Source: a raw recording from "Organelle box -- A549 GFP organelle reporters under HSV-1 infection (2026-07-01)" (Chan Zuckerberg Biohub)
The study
Live A549 human lung adenocarcinoma cells, each well carrying one GFP-tagged organelle marker, were left uninfected or given mCherry-tagged herpes simplex virus 1 (HSV-1) at MOI 3 and imaged on a spinning-disk confocal.

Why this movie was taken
It is one of 16 fields from infected well B2 with this marker; 9 uninfected fields come from well A2. It was not chosen for what it shows and may be uneventful. Four panels show one field: top left, GFP-tagged H2BC21, a chromatin marker (maximum projection, which may not span the cells' whole depth); top right, label-free phase, one plane; bottom left, the virus's mCherry, which fills infected cells, one plane; bottom right, Hoechst (DNA), one plane. Scale 0.351 µm per pixel. Seven frames, at 0, 3, 6, 9, 12, 15 and 18 h after virus was added; cells can move, divide or detach unseen between frames. Contrast is fixed, fluorescence is shown with gamma 0.7 and the brightest parts can saturate. Bleaching, drift and focus are uncorrected. Fields of one well may overlap and are not independent replicates.

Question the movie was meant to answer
Do chromatin, DNA stain, cell shape and viral mCherry signal change over 18 h after virus is added, and if so when and in which cells?

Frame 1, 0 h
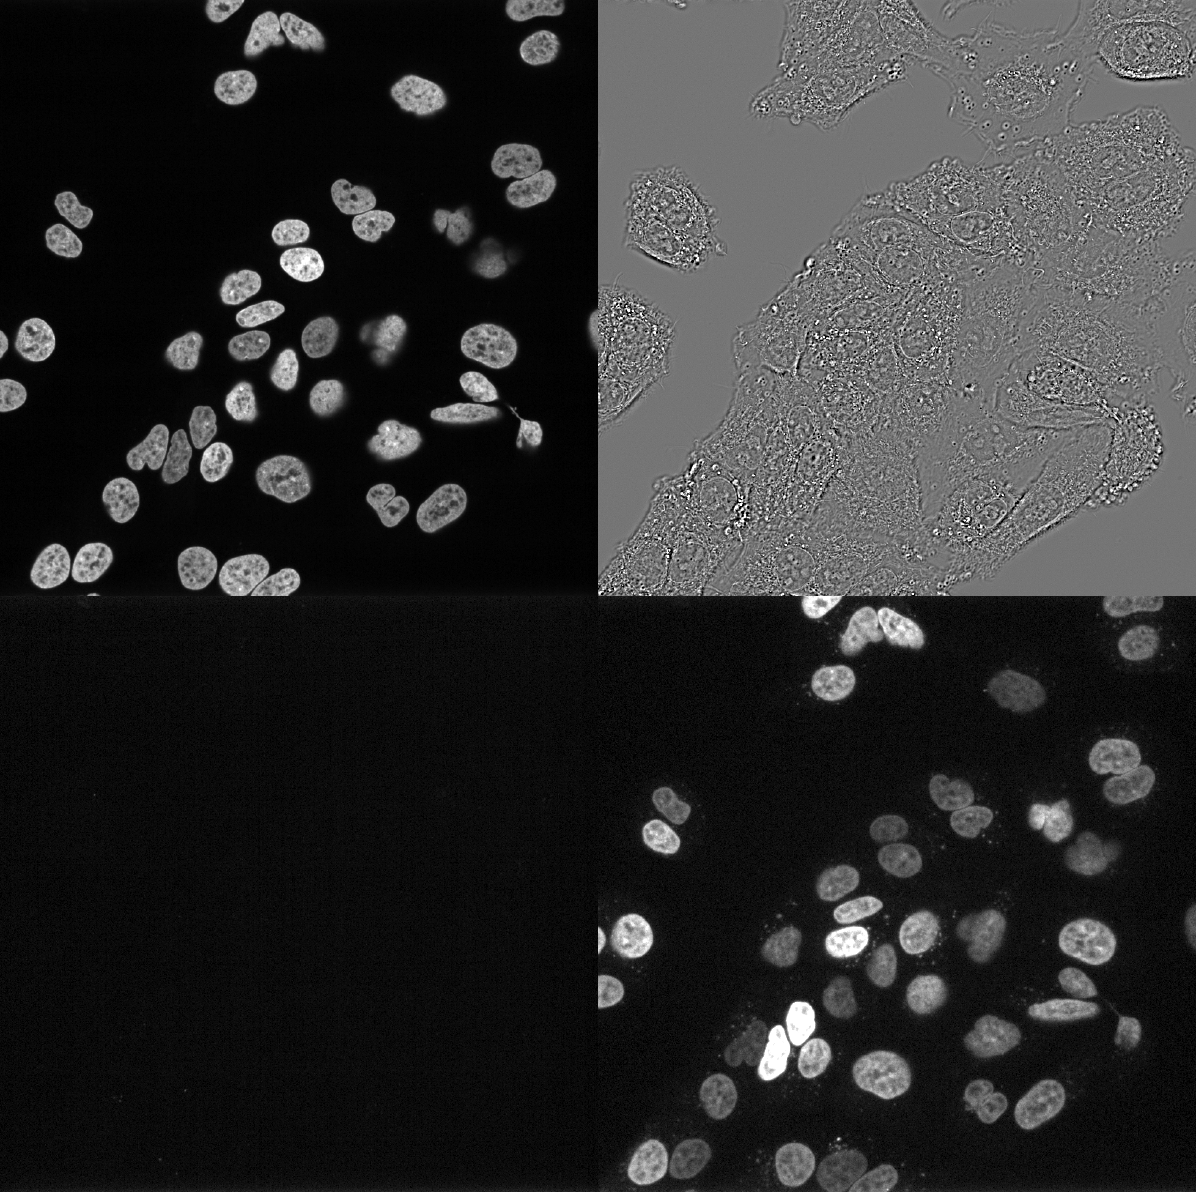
These A549 cells are lung adenocarcinoma epithelium, growing as a flat, cohesive island with a few cells apart from it. H2BC21-GFP is a core histone built into nucleosomes, so it reports where host chromatin lies, while Hoechst binds DNA directly and could in principle also stain viral DNA. In other work, HSV-1 capsids travel to nuclear pores and release their genome into the nucleus; viral genes then switch on in a cascade, and replication compartments grow and push host chromatin toward the nuclear rim. The mCherry needs viral gene expression, so it marks cells where infection has taken hold, not cells that virus has merely reached. The experiment asks when that happens and whether chromatin and cell shape change with it.

At 0 h no cell shows mCherry above background, as expected before the virus has had time to express genes. The nuclei are in interphase, with mottled chromatin and dark gaps that are probably nucleoli, and the cells are spread and attached. Some irregularity precedes infection: several nuclei are lobed, and a thin chromatin strand tethers one small nucleus to its neighbour, probably a bridge left by faulty segregation. Hoechst brightness varies widely between nuclei with similar H2B signal, probably through uneven dye uptake, so each nucleus is best compared with itself.

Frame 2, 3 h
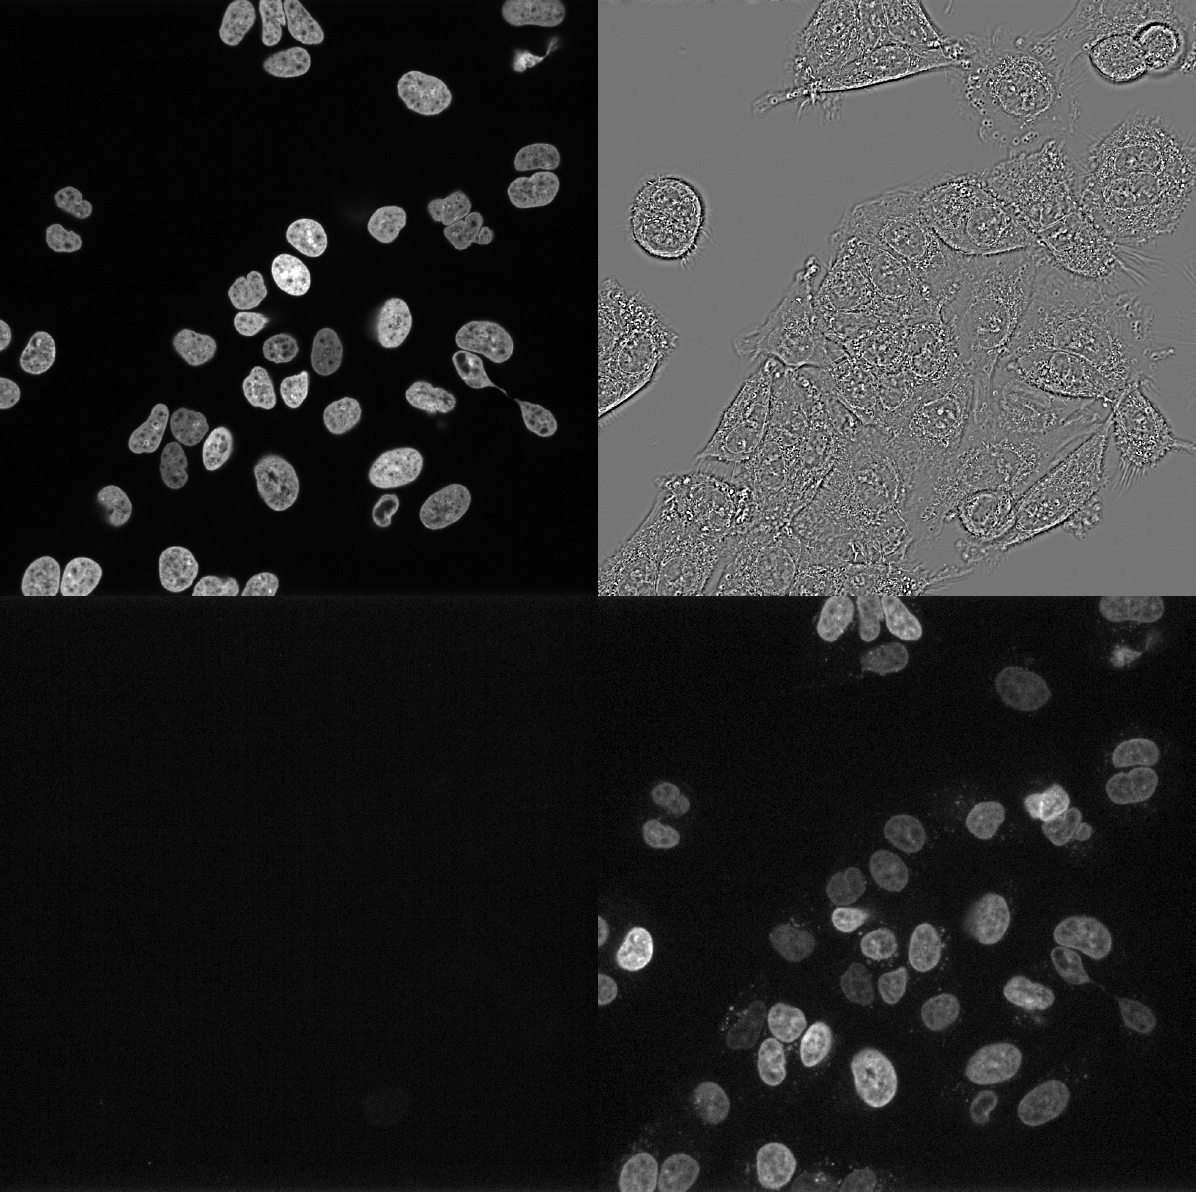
Infection is probably taking hold in one cell: near the lower edge of the island, the first faint mCherry appears over a rounded cell, so viral gene expression is just becoming detectable there. Its small nucleus has a dark interior with H2B and Hoechst confined to a curved rim. That fits an early replication compartment displacing host chromatin, but a large nucleolus or a nucleus already deformed could look similar. One of the two nuclei tethered by the chromatin bridge has comparable hollows without visible mCherry, so a hollow alone does not identify infection.

Cells are starting to pull in although almost none shows mCherry: the isolated pair of nuclei now sits in a rounded outline. Loss of adhesion is known in HSV-1 infection, and uninfected fields spread rather than retract over this interval, but without mCherry the cause in each cell is open. At the upper right, a spread cell's place is taken by two joined round bodies with compact chromatin drawn into a thread between them. This fits a late division with a chromatin bridge better than a simple retraction, though a dying cell is possible. Most nuclei keep mottled interphase chromatin. Nuclear Hoechst falls by about a third while H2B falls only about a tenth. Uninfected fields lose far less Hoechst, so bleaching alone does not explain it; dye loss from infected cells or uneven staining between wells could.

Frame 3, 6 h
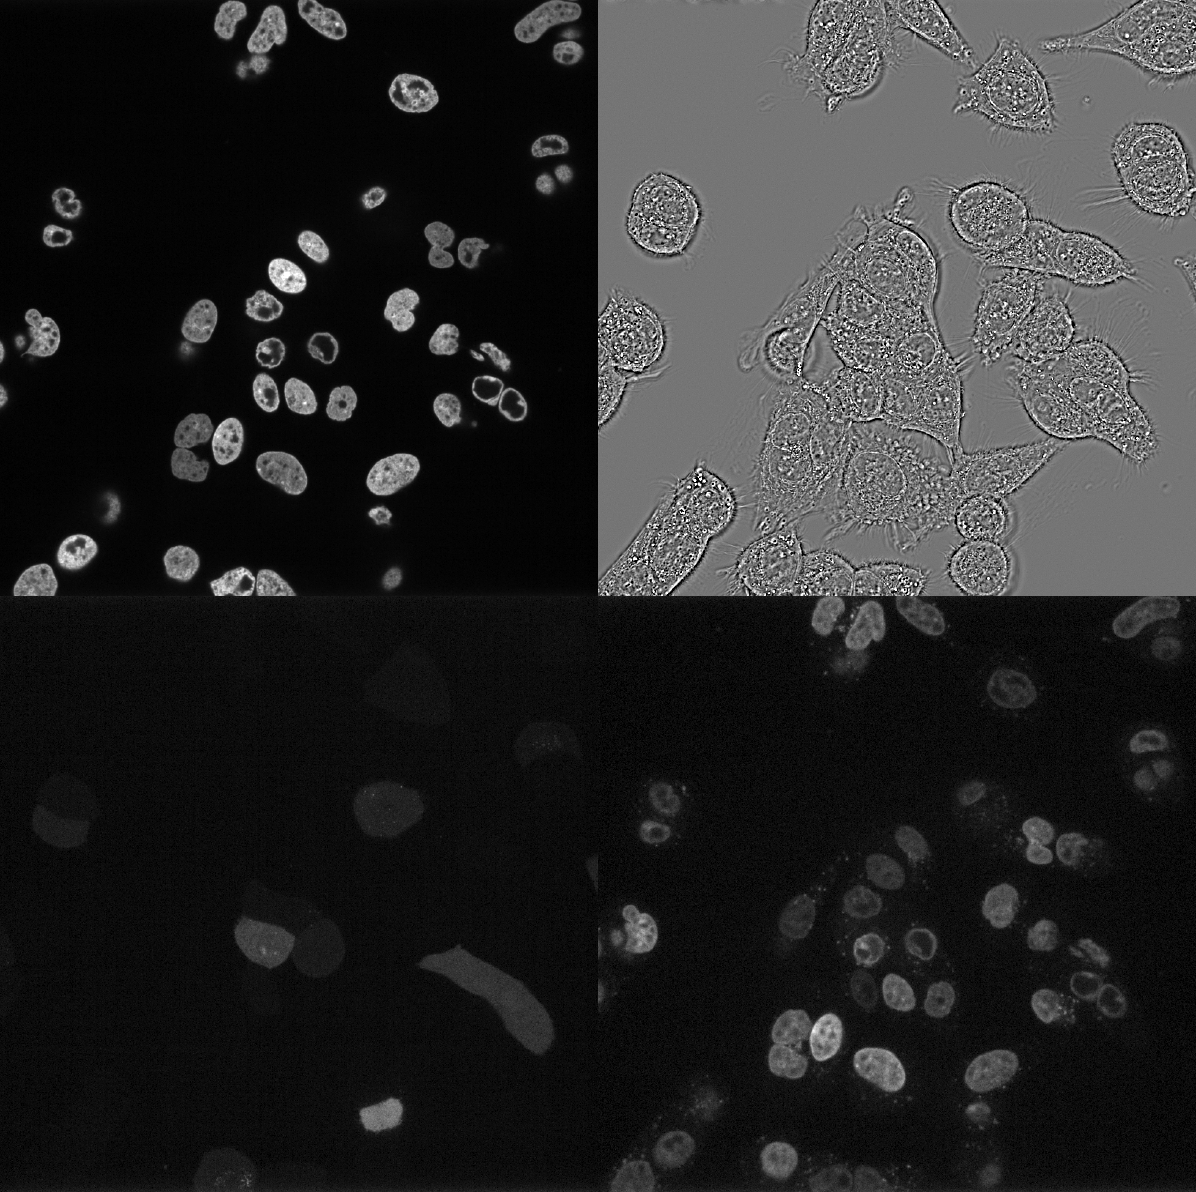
Viral gene expression is now established in a sizeable minority of cells, and host chromatin is being reorganised mainly in those same cells. mCherry marks about fifteen cells at very different levels, so infection is not synchronous; onset spreads over more than 3 h in other HSV-1 work even at higher MOI (PMC5671993). The cell that showed mCherry first is now brightest; it has shrunk and its nucleus is small and crumpled. Near the island's centre and in an elongated cell to the right, H2B is pressed into thin rims around dark interiors. Hoechst forms the same rims, so host chromatin has moved outward rather than merely lost H2B, probably displaced by viral replication compartments. The elongated cell's two ring-like nuclei are probably the formerly tethered pair, since its outline covers the places of both their cells. The large mottled nucleus beside that pair is gone, and two smaller mottled nuclei lie in its area, probably the products of a division.

The match is imperfect: one lower-left nucleus has cavities without clear mCherry. The island is also breaking up: cells covered about two thirds of the field at 3 h and cover just over half now, while uninfected fields keep filling in. Some mCherry-negative cells retract too, perhaps through infection below detection or lost neighbour contacts.

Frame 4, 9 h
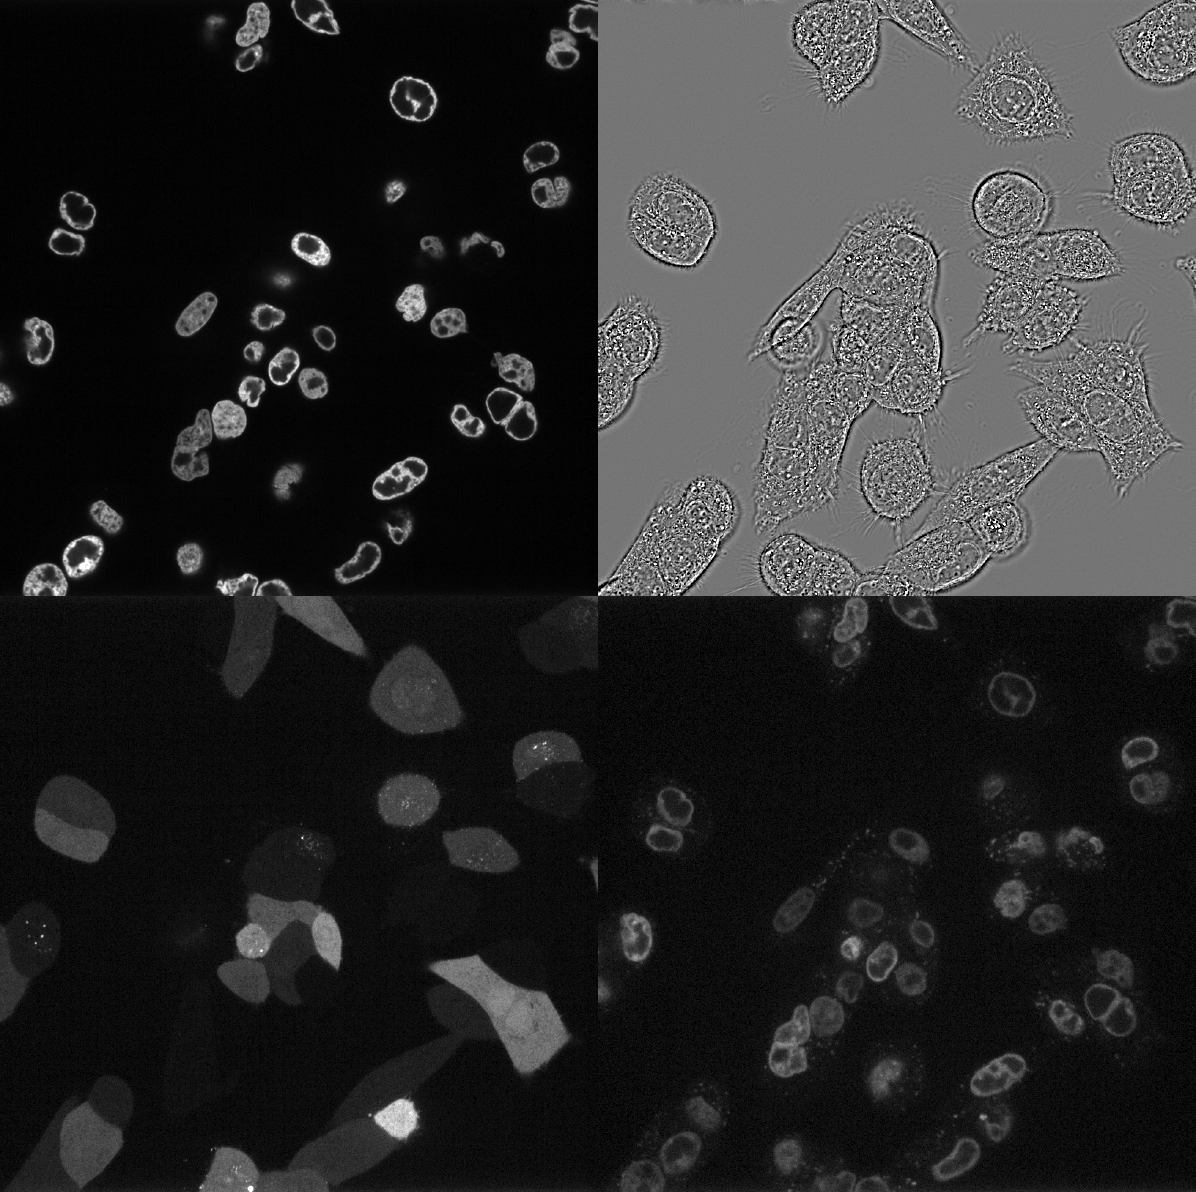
Viral expression has extended from a minority to most cells in view, and replication compartments have probably expanded in many of them. At MOI 3 most of these are likely late starters from the first round, although spread between cells cannot be excluded. Chromatin change tracks expression: the spread cell at the top, barely mCherry-positive at 6 h when its chromatin had already begun to part around cavities, is now clearly labelled, and its nucleus is an H2B and Hoechst rim around a hollow with a leftover strand. The large nucleus toward the lower right has several cavities split by chromatin strands while its mCherry is still faint, perhaps compartments that have not merged. The lower-left cell that had cavities without clear mCherry is now positive, so its reorganisation probably preceded detectable reporter.

The elongated cell's paired nuclei have swollen by about a quarter in outline area, and that cell has spread wider, so infection does not simply round cells. Conversely, a large cell below the island has retracted without clear mCherry, while an elongated nucleus with almost no mCherry stays mottled.

A faint H2B strand links the two mottled, weakly expressing nuclei beside the elongated cell, which suggests that the division between 3 and 6 h left its own chromatin bridge.

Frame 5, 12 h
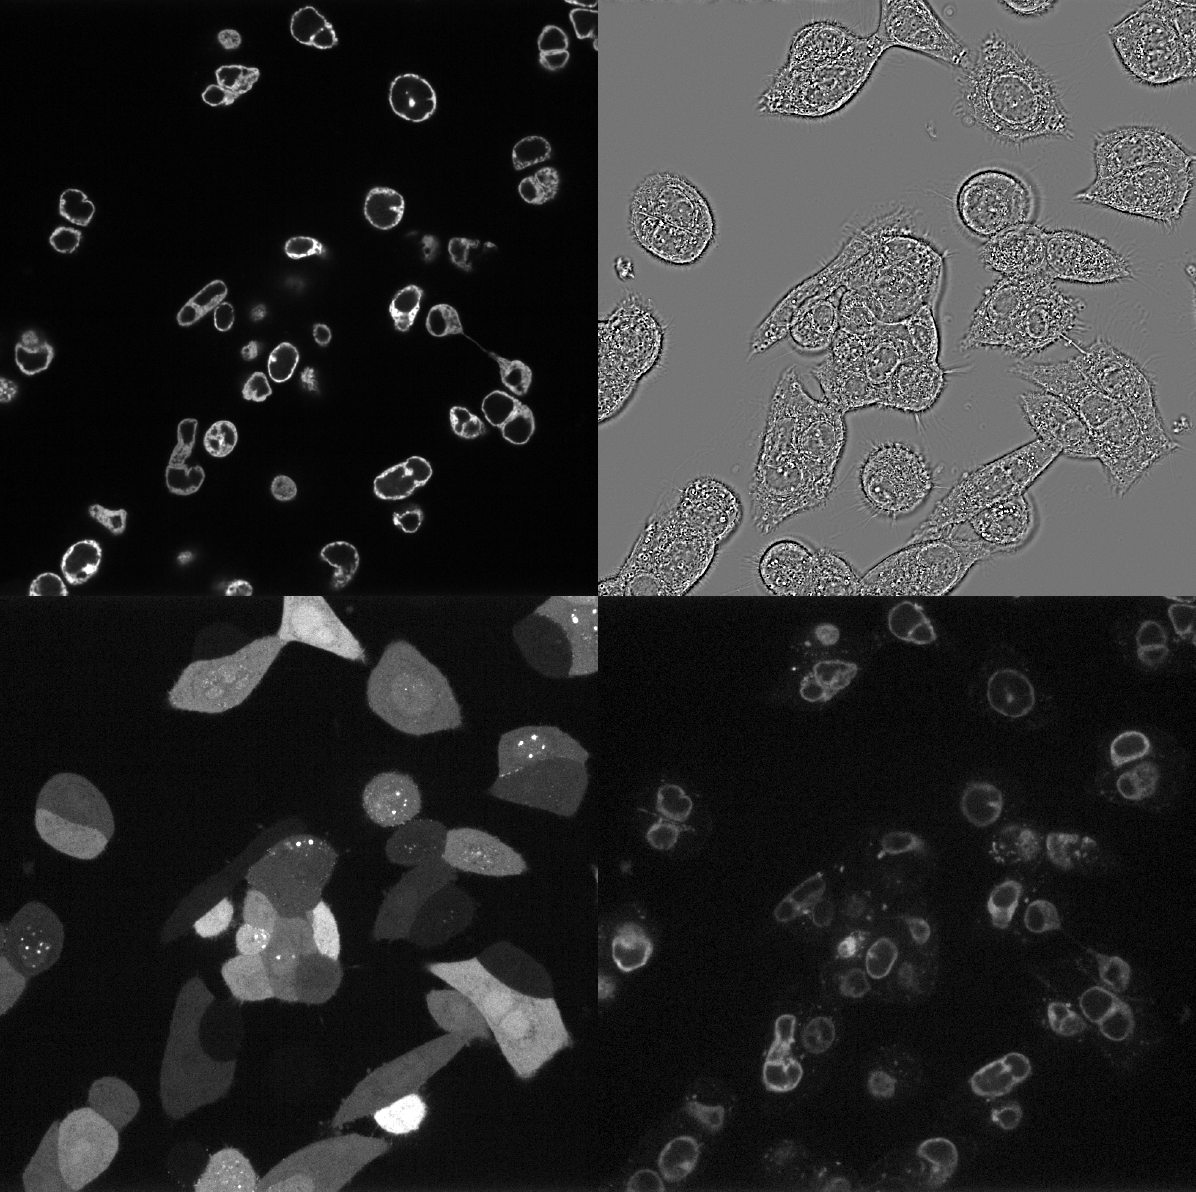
Viral expression has reached nearly every cell, and chromatin displacement has now extended to late-expressing cells. The elongated nucleus that was still mottled at 9 h has become a rim around cavities crossed by a chromatin bar, as its cell turns clearly, though dimly, mCherry-positive. A round nucleus just below the island has also opened into cavities while its mCherry is still faint, again suggesting that reorganisation does not need a strong reporter. The lower-right nucleus has lost most of its dividing strands, which fits replication compartments merging, as smaller compartments coalesce in other work (PMC6832731).

The two linked nuclei have hollowed too, with low mCherry, and their H2B bridge is now unmistakable. They are probably the daughters of the large nucleus that disappeared between 3 and 6 h rather than the pair tethered at 0 h, which fits the bright cell's two rings better. Replication compartments can therefore grow in nuclei still joined by host chromatin.

Shape still follows no single course: the pair at the right edge has respread, while the lower-left cells, already apart from the island, change little. The retracted cell below the island remains round and without a hollow, and its mCherry is only just above background, so it is either very slow or barely infected. Bright mCherry puncta have grown in several cells, perhaps protein collecting in lysosomes or aggregates.

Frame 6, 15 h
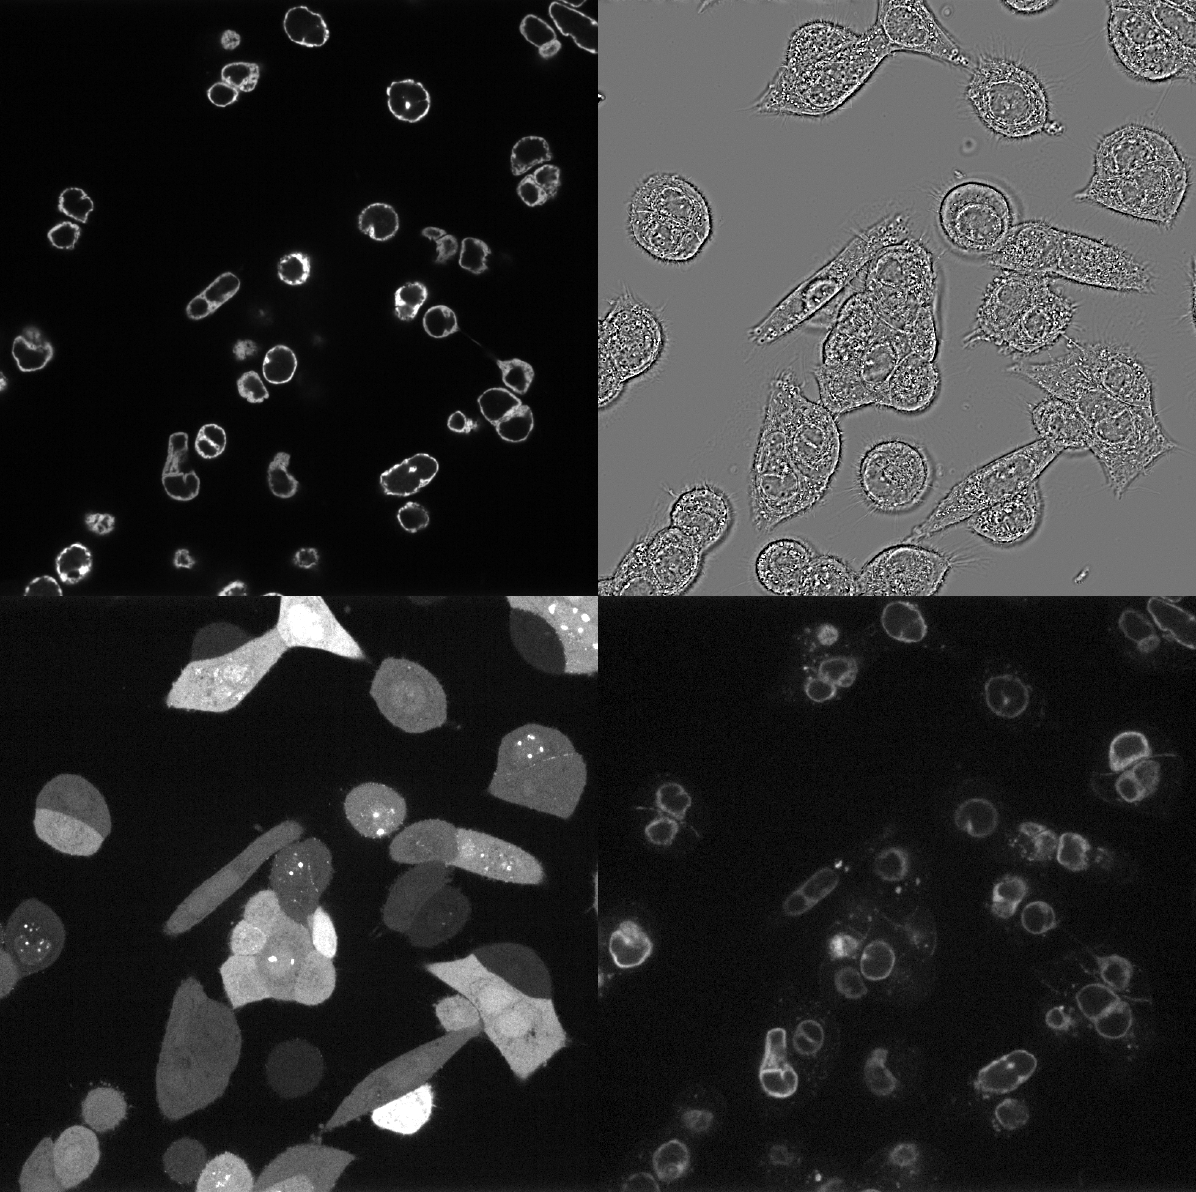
The last holdouts are now expressing viral genes, and late cells are catching up with early ones. The round cell below the island, only just above background at 12 h, is now plainly though dimly positive; its small mottled nucleus has become larger and bent, with H2B and Hoechst along a curved edge. Its rounding came many hours before this, so retraction can lead visible expression, and its infection may simply have been slow.

mCherry has risen in the elongated cell beside the island. Just below the island, a faint cell now matches its spread neighbour with no visible boundary, probably because its own expression has caught up. Its nucleus has cleared to two cavities divided by one chromatin bar, consistent with compartments merging. At the right edge, another dim and bright pair reach nearly the same mCherry level while keeping a visible border, so neighbours can equalise without joining.

Adhesion is failing unevenly: the spread cell near the top has pulled in to an oval. A small, bright mCherry cell between the elongated cell and the island is gone from the mCherry plane, and its nucleus is no longer seen; it may have detached, or lifted out of focus, since a round body now overlies the elongated cell. The chromatin bridge still joins its two nuclei, the upper now rounder and more hollow.

